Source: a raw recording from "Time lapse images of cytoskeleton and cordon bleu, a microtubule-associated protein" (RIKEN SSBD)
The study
The authors ask how microtubules affect condensate formation and actin assembly by the actin nucleator Cobl (cordon-bleu) at epithelial junctions. They use cell recordings and cell-free assays with purified proteins.

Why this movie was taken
It is the actin-alone control, without Cobl or microtubules, for a set of TIRF polymerization assays that also includes actin with microtubules and actin with Cobl and microtubules. It appears to be one of several replicates. There are no cells. Grey is 1 µM rabbit skeletal muscle actin (20% Alexa Fluor 488-labelled), mixed as monomers into polymerization buffer at room temperature with 0.5% methylcellulose, on glass coated with inactivated (NEM) myosin to tether filaments. Concentrations are from the general protocol. Single panel, 0.16 µm per pixel, field 82 µm; 91 frames, 10 s apart, 0 to 15 min. Time zero is the first frame; the delay after mixing is unknown. TIRF shows only what lies close to the glass. Frames are lightly smoothed with one fixed contrast (gamma 0.85) and no bleach or drift correction; brightness cannot be compared with other movies.

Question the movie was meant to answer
Without Cobl or microtubules, does actin assemble at the glass surface over this period, and if so, when, how much and in what arrangement?

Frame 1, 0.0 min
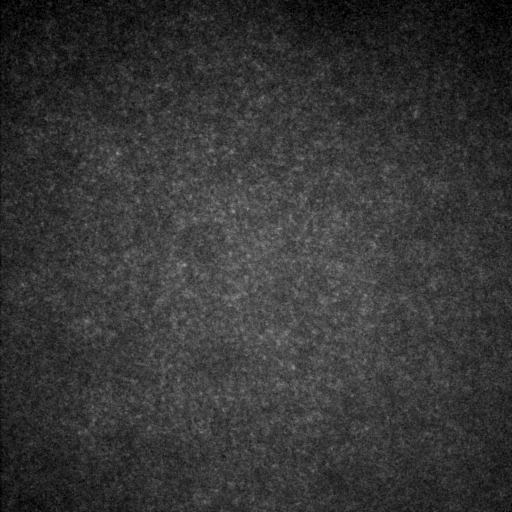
The system is purified muscle actin polymerizing on its own. Monomers (G-actin, 1 µM) have been moved into polymerization buffer, where they can join end to end into helical filaments. From other work, spontaneous assembly begins slowly because actin dimers and trimers fall apart quickly. Once a nucleus survives, it elongates mainly at its barbed end, at roughly ten subunits per second at this concentration, or about 1.6 µm per minute; tethering by inactivated myosin hardly changes this (PMC4375888). Net growth stops when free monomer falls to the critical concentration, near 0.1 µM. Inactivated myosin should hold filaments on the glass without sliding them, and methylcellulose crowds them toward it. With neither Cobl nor microtubules present, any filaments must come from actin's own nucleation, giving the baseline against which those partners are judged.

At this first time point, actin shows no clearly resolved filament network at the glass. The labelled actin gives a diffuse, grainy haze, most likely monomer in solution or stuck to the surface; its brighter centre probably reflects uneven illumination. The scattered faint specks could be short oligomers, adsorbed actin or noise, and a few barely visible streaks may be early filaments, but one frame cannot settle this. Actin therefore appears to be in, or just leaving, its nucleation lag.

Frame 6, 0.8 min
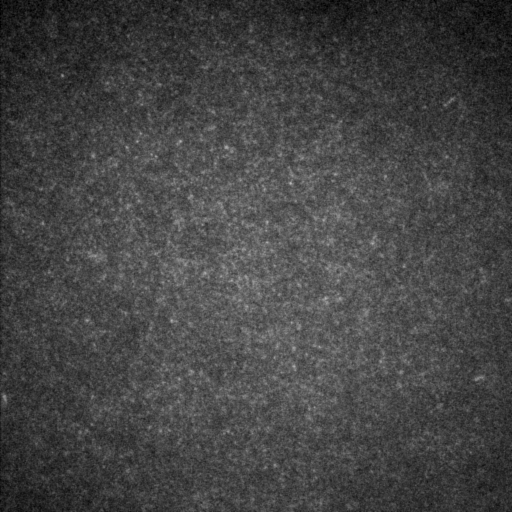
Actin is leaving its nucleation lag: a few short filaments, about 1–2 µm long, now lie at the glass, while most labelled actin remains haze. One rod near the upper right is present from 0.2 min and stays in roughly the same area, but its angle changes from frame to frame. If it is a single filament, it is probably pivoting on one tether or held only loosely by methylcellulose crowding. Rods near the side edges also shift between frames, so the inactivated myosin has not yet pinned them.

No rod clearly lengthens. Even at the expected 1.6 µm per minute, a filament about 2 µm long at 0.2 min needs over a minute of growth, so it probably nucleated before recording began and then settled onto the glass, rather than growing there from scratch. The haze brightens by about a fifth, perhaps from actin gathering at the surface, but focus settling could do the same. Spontaneous nucleation appears rare so far.

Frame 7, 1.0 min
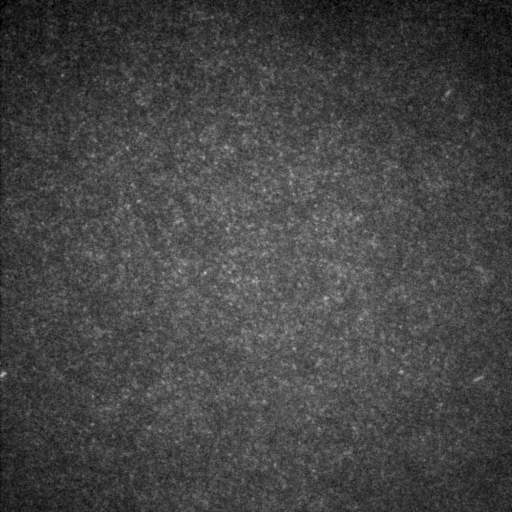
Actin remains mostly unassembled at the glass, with no new filament population over these 10 seconds. The rod near the lower right keeps its position and nearly its angle, so it is probably now held by inactivated myosin. The upper-right rod shifts by about a micrometre and tilts more steeply, as expected if it is still loosely tethered. The left-edge rod lies about 4 µm from its last position at a new angle, so it either slid under methylcellulose crowding or was replaced by another filament.

The rods remain about 2 µm long, but the expected growth over this interval, under 0.3 µm, is close to the resolution limit, so their elongation cannot be judged. A few specks in the centre persist in place, probably as adsorbed actin or short oligomers, while most come and go. The haze no longer brightens, which weakens the earlier suggestion that actin was steadily gathering at the surface.

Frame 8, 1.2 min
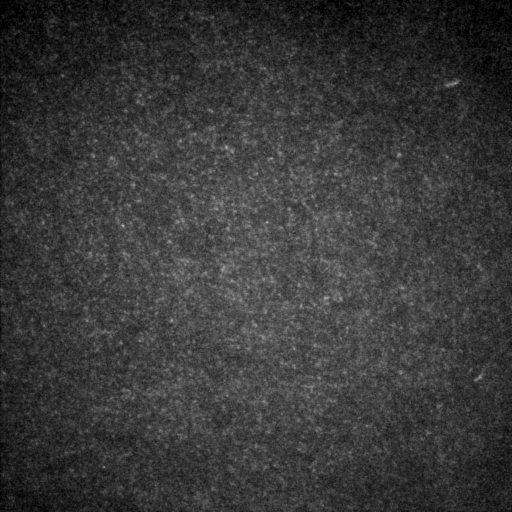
Actin is still mostly unassembled at the glass, and the few filaments present are moving rather than multiplying. The lower-right filament keeps its lower end in place while the rest swings to a steeper angle and seems to bend. This corrects my earlier reading that it was held: it is probably tethered by inactivated myosin near one end, with the remainder free to fluctuate thermally.

The upper-right filament moves nearly 2 µm and swings to a shallower angle, so a single fixed tether explains it less well than loose confinement by methylcellulose. It also looks longer and brighter, about 2.5 µm, but that gain exceeds the expected 10-second growth; more of it probably now lies flat within the thin TIRF layer. The haze drops by about an eighth in this single step, too abruptly for two or three filaments to have consumed monomer, so a focus or illumination change is likelier. The left-edge filament is gone, having left the field or the glass, which argues against depolymerization being needed. Specks continue to come and go, with no sign of a nucleation burst.

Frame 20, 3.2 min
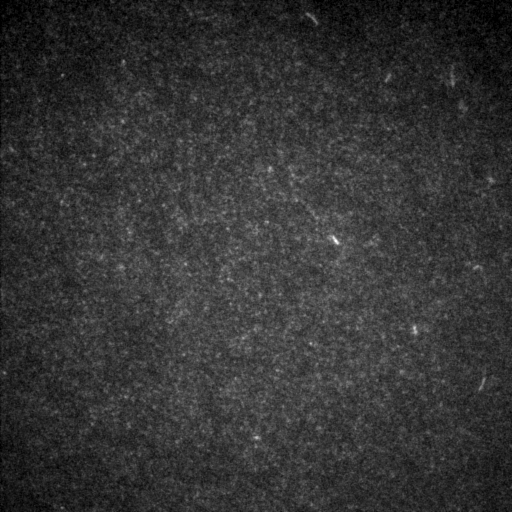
Actin filaments are accumulating slowly at the glass, from about two at 1.2 min to roughly seven or eight short rods, mostly 1–3 µm, with no burst of assembly. Newcomers appear singly from about 1.8 min, at scattered sites. The bright central rod first appears at 2.2 min already about 1–2 µm long, then only pivots. That suits a preformed filament or small bundle landing, rather than nucleation in place. A faint thread several micrometres long leads toward it from 2.5 min; it may be a separate filament or an extension, but growth cannot be traced.

The upper-right filament settles at about 2.2 min, so contrary to my last note, it has probably caught an inactivated-myosin tether. From then one end stays fixed while the other creeps outward by nearly half a micrometre, taking it from about 2.7 to 3.2 µm. This looks like slow growth at one end, well below the roughly 1.6 µm expected over that minute. The haze dims slowly, but so little polymer makes bleaching likelier than monomer depletion.

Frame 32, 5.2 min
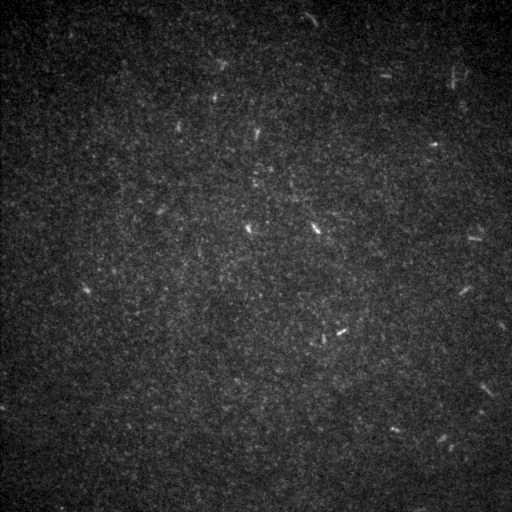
Actin filaments are now collecting at the glass faster: about eight short rods at 3.2 min become roughly twenty at 5.2 min, with most of the increase after about 4.2 min. They lie at scattered sites and angles, with no foci, branches or network. Most are only 1–3 µm long, and several appear abruptly at that size, so capture of filaments formed in solution still fits better than nucleation on the surface.

Some held filaments do lengthen, but slowly. The upper-right one keeps one end fixed while the other advances, from about 3.2 to 3.7 µm, and the tethered rod at the lower right grows from roughly 2.3 to 2.8 µm as it pivots; the rod at the top gains nothing clear. A rate near 0.25–0.3 µm per minute is under two subunits per second, about a fifth of that expected at 1 µM. Less polymerizable actin than the nominal 1 µM or partly blocked ends could explain that, but the movie cannot distinguish them. The upper-right filament gains a neighbour by 4.8 min.

The central rod no longer just pivots: it wanders micrometres and is absent at 4.5 min. The faint thread stays in place without it, so it is probably a separate, surface-held structure rather than an extension.

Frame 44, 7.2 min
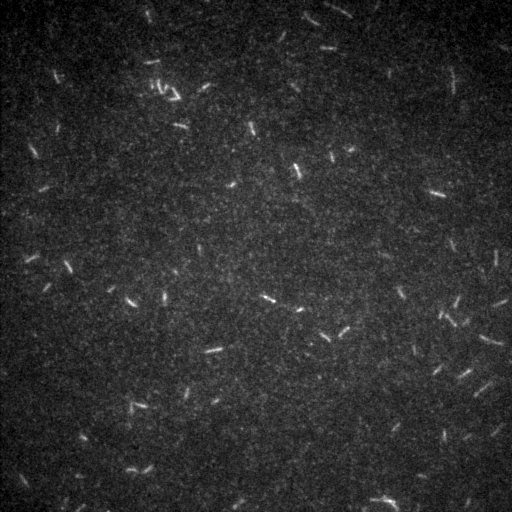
Actin filaments are now building up steadily at the glass, from about twenty to roughly sixty in two minutes, without a sudden burst or a spreading focus. Many newcomers appear between frames already 2 µm or longer, so a growing pool of filaments in solution, captured by crowding and inactivated myosin, still explains the rise best. Continued spontaneous nucleation probably feeds that pool.

The filaments are also becoming longer, typically 2–3 µm. The upper-right one keeps one end in place while the other advances steadily, from about 3.7 to 4.5 µm, and the lower-right rod reaches about 3.7 µm. Elongation is therefore real, at roughly 0.3–0.4 µm per minute. Because only one end moves, at a steady pace, true end growth explains it better than tilt into the TIRF layer; the moving end is probably the barbed one, since pointed ends should be slower still.

Capture remains reversible: the bright rod near the centre shifts several micrometres at about 6.0–6.2 min, then lies almost still from 6.3 min, apparently recaptured at a new site. The V shapes at upper left assemble from separate rods coming close together, so they are probably chance contacts rather than branches.

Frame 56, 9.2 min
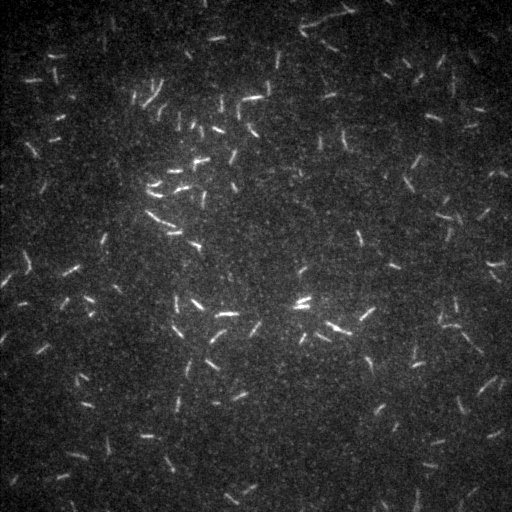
Actin filaments keep accumulating without a burst: roughly sixty at 7.2 min become a little over a hundred at 9.2 min, adding about as many as in the previous two minutes. They are now unevenly spread, with a loose cluster left of centre growing from a few rods at 7.5 min to about twenty. Its members shift and reorient between frames, so this is probably gathering on patches that hold filaments better, or drift under crowding, rather than nucleation from a focus.

Most filaments are 2–3.5 µm. The upper-right one reaches about 5 µm, its free end still advancing at roughly 0.3 µm per minute, so growth has not slowed as filaments multiply. The longest filament arises differently: at the top, two rods of about 4 µm touch at 8.2 min and by 8.7 min form one smooth line of 8–9 µm that bends as a unit. Its length matches the sum of the two, so end-to-end annealing is likely. Near the centre, two rods at an angle at 8.5 min lie side by side by 8.8 min, perhaps aligned by methylcellulose. The V-shaped group keeps changing shape and loosens, supporting chance contacts over branches.

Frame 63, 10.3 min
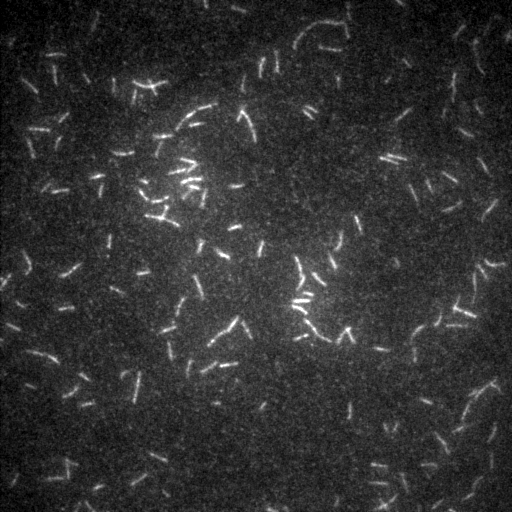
Actin filaments keep accumulating gradually, from a little over a hundred to perhaps 120–130, and they increasingly touch one another. The cluster left of centre stays in roughly the same area while its members reorient and regroup. Nearer the centre, the side-by-side pair becomes a star-shaped group by 10.0 min, then a loose zigzag by 10.3 min. Contacts that change this quickly suggest crowding and collisions on a surface that holds filaments locally, not branching or stable crosslinking.

The long line at the top bends into a smooth arc about 10 µm long while staying continuous. This strengthens the case for a single filament made by annealing, since actin is flexible over this length. Other long arcs look segmented, so they may be rods merely lying end to end.

The upper-right filament reaches about 5.5 µm as its free end keeps creeping outward. A rod at the left edge is equally well held but stays near 4 µm, so some tethered filaments grow and others do not, perhaps because their fast-growing ends are blocked. Many others remain mobile.

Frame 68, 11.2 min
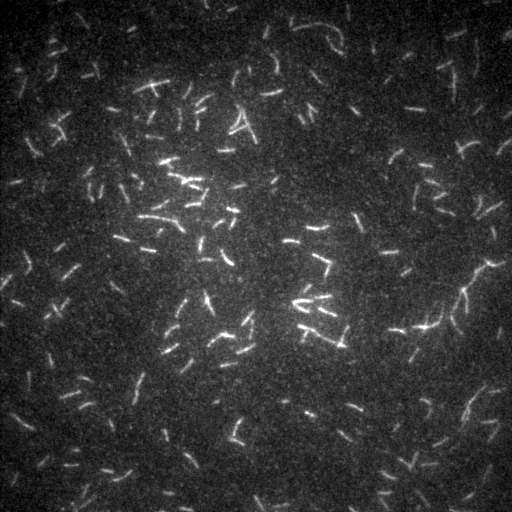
Actin is still adding filaments gradually at the glass, to perhaps 140, while contacts between existing filaments increasingly shape the arrangement. Just right of centre, rods gather into a compact knot around 10.5–10.8 min, then spread apart while a few stay put. This second reversible gathering fits locally stickier patches plus methylcellulose crowding, rather than a nucleation focus.

Near the right edge, rods that were separate at 10.3 min meet into a forked, segmented chain over 10 µm long. Above the left cluster, a V keeps its apex in place, probably at a myosin tether, and becomes an A when another rod settles across it. Both look branched, but neither needs branching to form. In the left cluster, a filament just under 6 µm suddenly extends to nearly 8 µm with a kink, too fast for subunit addition, so another rod probably abuts it; annealing is unproven.

The long top arc flexes while remaining continuous, still favouring one filament, though its hooked end may include a neighbour. The upper-right filament reaches about 5.8 µm, more than twice its length when first held at 2.2 min, with one end fixed throughout. Slow growth at one end therefore continues beneath the reshuffling.

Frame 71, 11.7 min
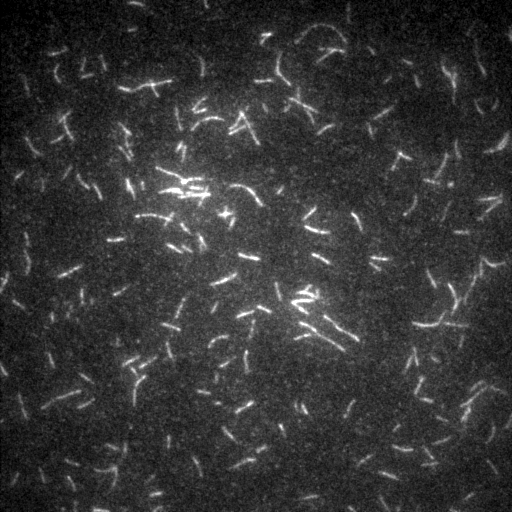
Actin filaments are mainly being rearranged over this half minute, with their number still near 140–150 and no burst of nucleation. Several apparent structures come apart. The forked chain at the right breaks into separate rods, and the nearly 8 µm kinked filament in the left cluster splits back into a roughly 5.5 µm filament and a short neighbour, showing that this was abutment rather than annealing. Rods around the left cluster's bright overlap regroup repeatedly while that overlap stays put, probably at a tether or sticky patch. The A also persists, though a visiting rod comes and goes.

End-to-end joining remains possible elsewhere. Beside the left cluster, two rods lie almost tip to tip at 11.5 min, then appear as one smooth 6 µm curve. Collision and annealing could explain this far better than subunit addition, but one frame cannot prove it. The top arc stays continuous at about 10 µm, while its hook resolves largely into neighbouring rods.

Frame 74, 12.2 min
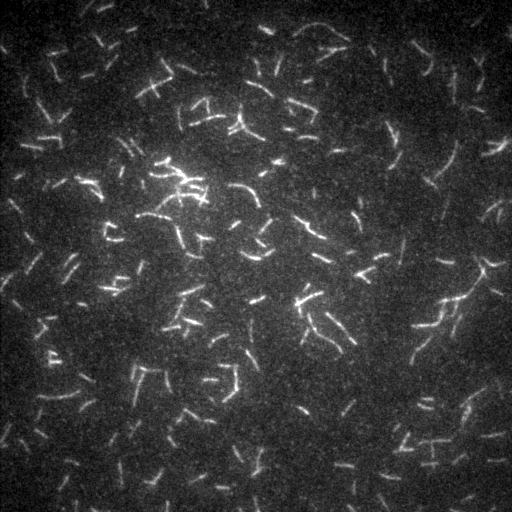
Over this half minute actin's visible changes are mostly reshuffling, because slow growth of about 0.15 µm per filament is too small to see in 30 seconds. Filament number stays near 150, yet total filament length at the glass goes on rising. The roughly 6 µm filament below the left cluster keeps its left end fixed while its free end swings; it has held this length since 10.5 min, so this one seems stalled, whereas the upper-right filament has crept to about 6 µm.

The 6 µm curve beside the left cluster stays smooth and continuous in every frame, which strengthens the annealing interpretation, although its joining was not resolved. Toward the upper right, a short rod and a longer neighbour touch at 11.5 min, part at 11.7 min, then form one smooth curve of about 6–7 µm that persists, a second candidate. By contrast, a line of about 8 µm below the left cluster forms and breaks apart within 10 seconds, as expected for mere abutment.

The right-hand chain re-forms as a zigzag, so its rods probably stay loosely held within reach of one another. The A opens into a Y with changed angles, again arguing against rigid branches.

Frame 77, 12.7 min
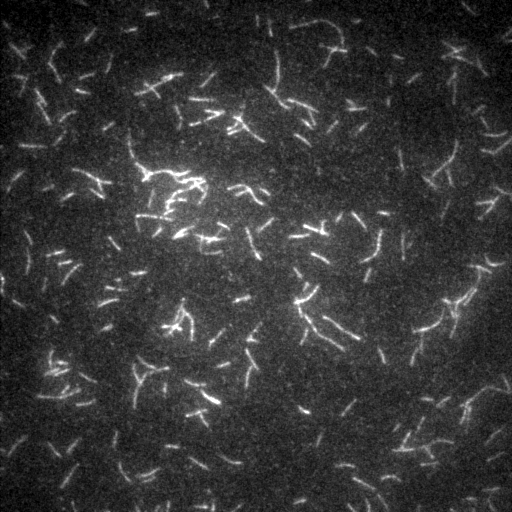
Actin filaments continue to collide, regroup and separate, while their number rises little, to perhaps 150–160. The filament below the left cluster still has its left end fixed and stays near 6 µm, so it remains stalled. The upper-right filament is now about 6.2 µm, so monomer is still being added elsewhere.

The top arc curls its right side down toward a neighbouring group without breaking, keeping a contour of roughly 10–11 µm. Actin's known persistence length is also about 10 µm, so thermal bending can account for this shape. The 6 µm curve beside the left cluster also stays continuous as other rods meet or cross it, which further supports annealing. Near the top centre, a line of about 6–7 µm lies where there was a 3–4 µm rod and persists from 12.3 min; joining is possible, but replacement by another filament is not excluded.

By contrast, the left cluster acquires a chain over 10 µm long within 10 seconds. Its kinks and uneven brightness suggest abutting filaments. The Y keeps its junction and the same three arms, which only bend a little. Since one arm arrived earlier as a separate rod, a shared tether explains this steadiness without a branch.

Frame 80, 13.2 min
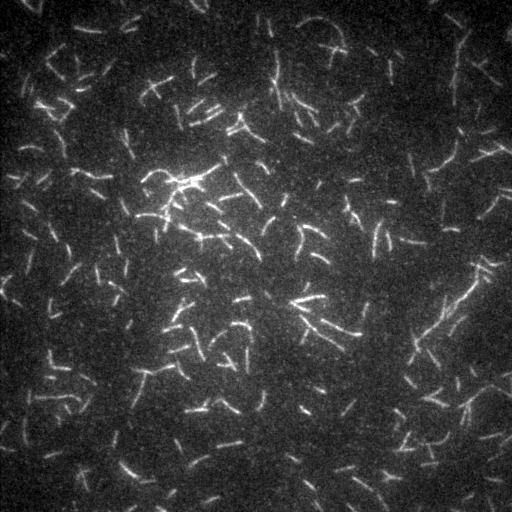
Crowding and collisions drive most of what the actin filaments visibly do here, with perhaps 160 at the glass, while slow growth goes on beneath. The filament below the left cluster keeps its fixed left end, but other rods now overlie its free end, so its length can no longer be followed. The upper-right filament's free lower end has crept on to give about 6.4 µm.

The cluster's chain of over 10 µm loses its upper-left tail by 12.8 min, confirming abutment, and the tuft below centre-left comes apart into separate rods. Conversely, the right-hand zigzag draws into a nearly straight, beaded line over 15 µm long. Its brighter patches and fraying ends suggest overlapping filaments, probably aligned by methylcellulose depletion rather than fused.

Toward the upper right, rods meet the fixed end of that slowly growing filament from 12.8 min and line up with it over about 12 µm within half a minute, far too fast for subunit addition. The Y narrows, then opens nearly into a T around roughly the same junction, again unlike a rigid branch. The top arc flexes but stays continuous at 10–11 µm.

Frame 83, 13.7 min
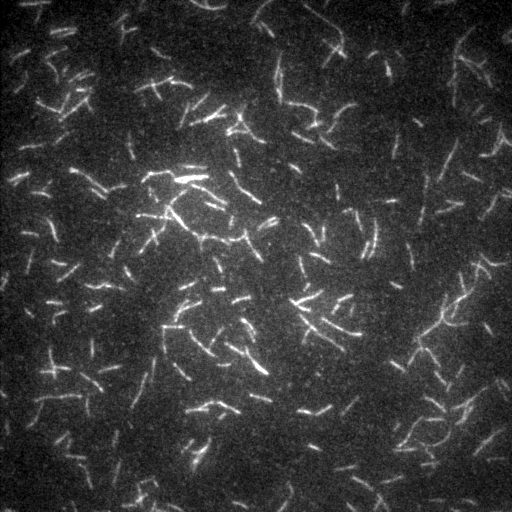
Side-by-side packing of actin filaments is the main change over this half minute, with their number near 160–170. In the left cluster, the bright overlap contracts through a star at 13.3 min into a thick bar about 5 µm long. With no crosslinker added, methylcellulose depletion probably drives this bundling; in other work, methylcellulose above about 0.2% bundled much denser actin by itself (PMC2443286).

A second thick patch below it brightens through 13.5 min, then thins within 10 seconds as a kinked chain of nearly 20 µm appears, running down and to the right. Elongation cannot be that fast, so the bundled filaments probably slid or swung apart and met neighbours. The filament with the fixed left end is partly hidden where others cross it.

The right-hand line stays in place but kinks and splays side arms, supporting loose overlap over fusion. The top arc uncurls while remaining continuous: its right end stays put as its left end swings outward, and its contour remains near 10 µm. That further supports a single flexible filament held near one end. Growth over 30 seconds is too small to see, but the upper-right filament's free end is still advancing.

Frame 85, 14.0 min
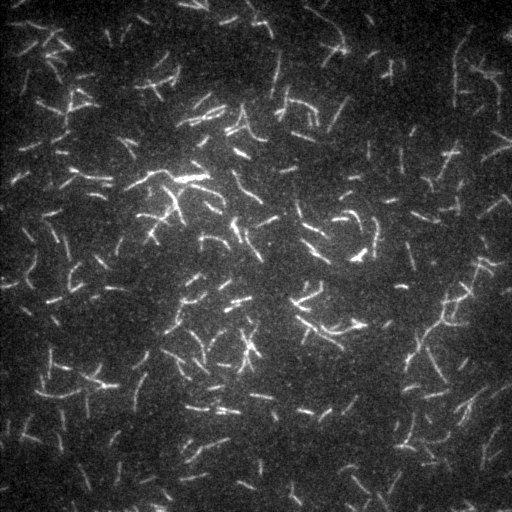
Actin keeps trading contacts, while filaments number about 170; 20 seconds is too short to resolve the continuing slow assembly. The nearly 20 µm chain breaks within 10 seconds into a crossing rod, a short arc and a separate lower filament, confirming abutment. The thick patch farther down also loosens into single rods, several of which then cross in a star. A new compact wedge forms right of centre where two or three rods meet, so side-by-side packing is reversible and needs no crosslinker.

The left cluster's bar is steadier. It stays about 5 µm long and bright while neighbours swing, perhaps because its filaments overlap over more length or share tethers.

Toward the upper right, a smooth line of about 13 µm keeps its shape as side rods move away. Its lower half is the filament held since 2.2 min, now about 6.6 µm and still growing at its free end; its upper half came from rods that met the other end. It is another candidate for annealing, though tight overlap remains possible.

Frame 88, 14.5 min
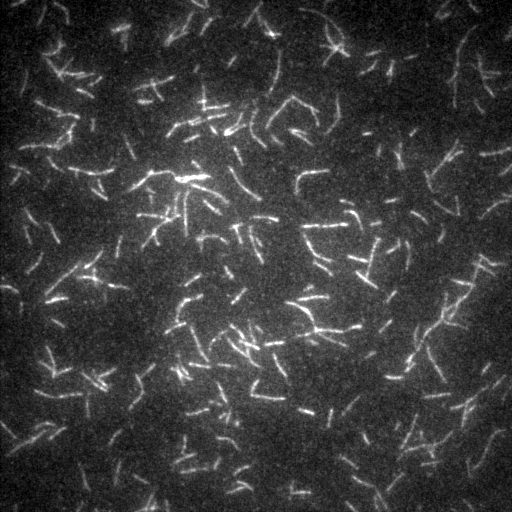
Actin filaments continue to collide and separate, and some now seem to join end to end, while their number reaches perhaps 170–180 or more; overlap hides some. The compact wedge right of centre comes apart into separate rods within 10 seconds, confirming that its packing was transient. The star farther down also opens, and a looser, changing tangle gathers nearby.

Just above the former wedge, rods of roughly 4 and 2.5 µm give way to one curved line of about 7 µm by 14.2 min. That line then straightens without separating, so its length and persistence make annealing plausible, although beading leaves tight abutment possible. Below it, a short rod meets a neighbour at a kink by 14.3 min, which becomes a smoother bend by 14.5 min, a weaker candidate.

The left cluster's bar remains about 5 µm long as its neighbours swing, favouring overlap or shared tethers. Filaments lengthen in two ways: sudden gains of several micrometres come from contact or joining, while subunit addition goes on slowly, as at the free end of the upper-right line, too slowly to show in half a minute.

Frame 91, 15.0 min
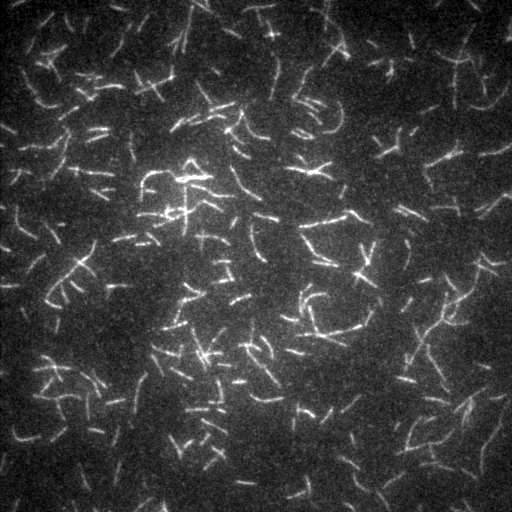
Actin ends the recording as roughly 180–220 scattered filaments, mainly 2–5 µm long, still colliding and rearranging. The curved line of about 7 µm right of centre stays continuous as its right end meets another rod, which strengthens the annealing case. Below it, a short rod packs side by side with its neighbour, then splays away by 15.0 min, so that contact was reversible. The inverted V above breaks into separate rods, showing abutment. The left bar and the 13–14 µm upper-right line persist, and crossing rods do not break them.

Over 15 minutes, actin alone therefore assembles gradually. Filament number climbs most steeply from about 6 to 10 min, but total filament length at the glass keeps rising at an undiminished 0.1 mm or so per minute to the end, because filaments also lengthen. The upper-right filament's free end has advanced from 2.2 min to the close, at about 0.3 µm per minute overall, to reach 6.9 µm. Polymerizable monomer is therefore not visibly exhausted. Spontaneous nucleation, capture from solution and slow elongation can account for this loose, randomly oriented population, without a nucleation focus or convincing branching.

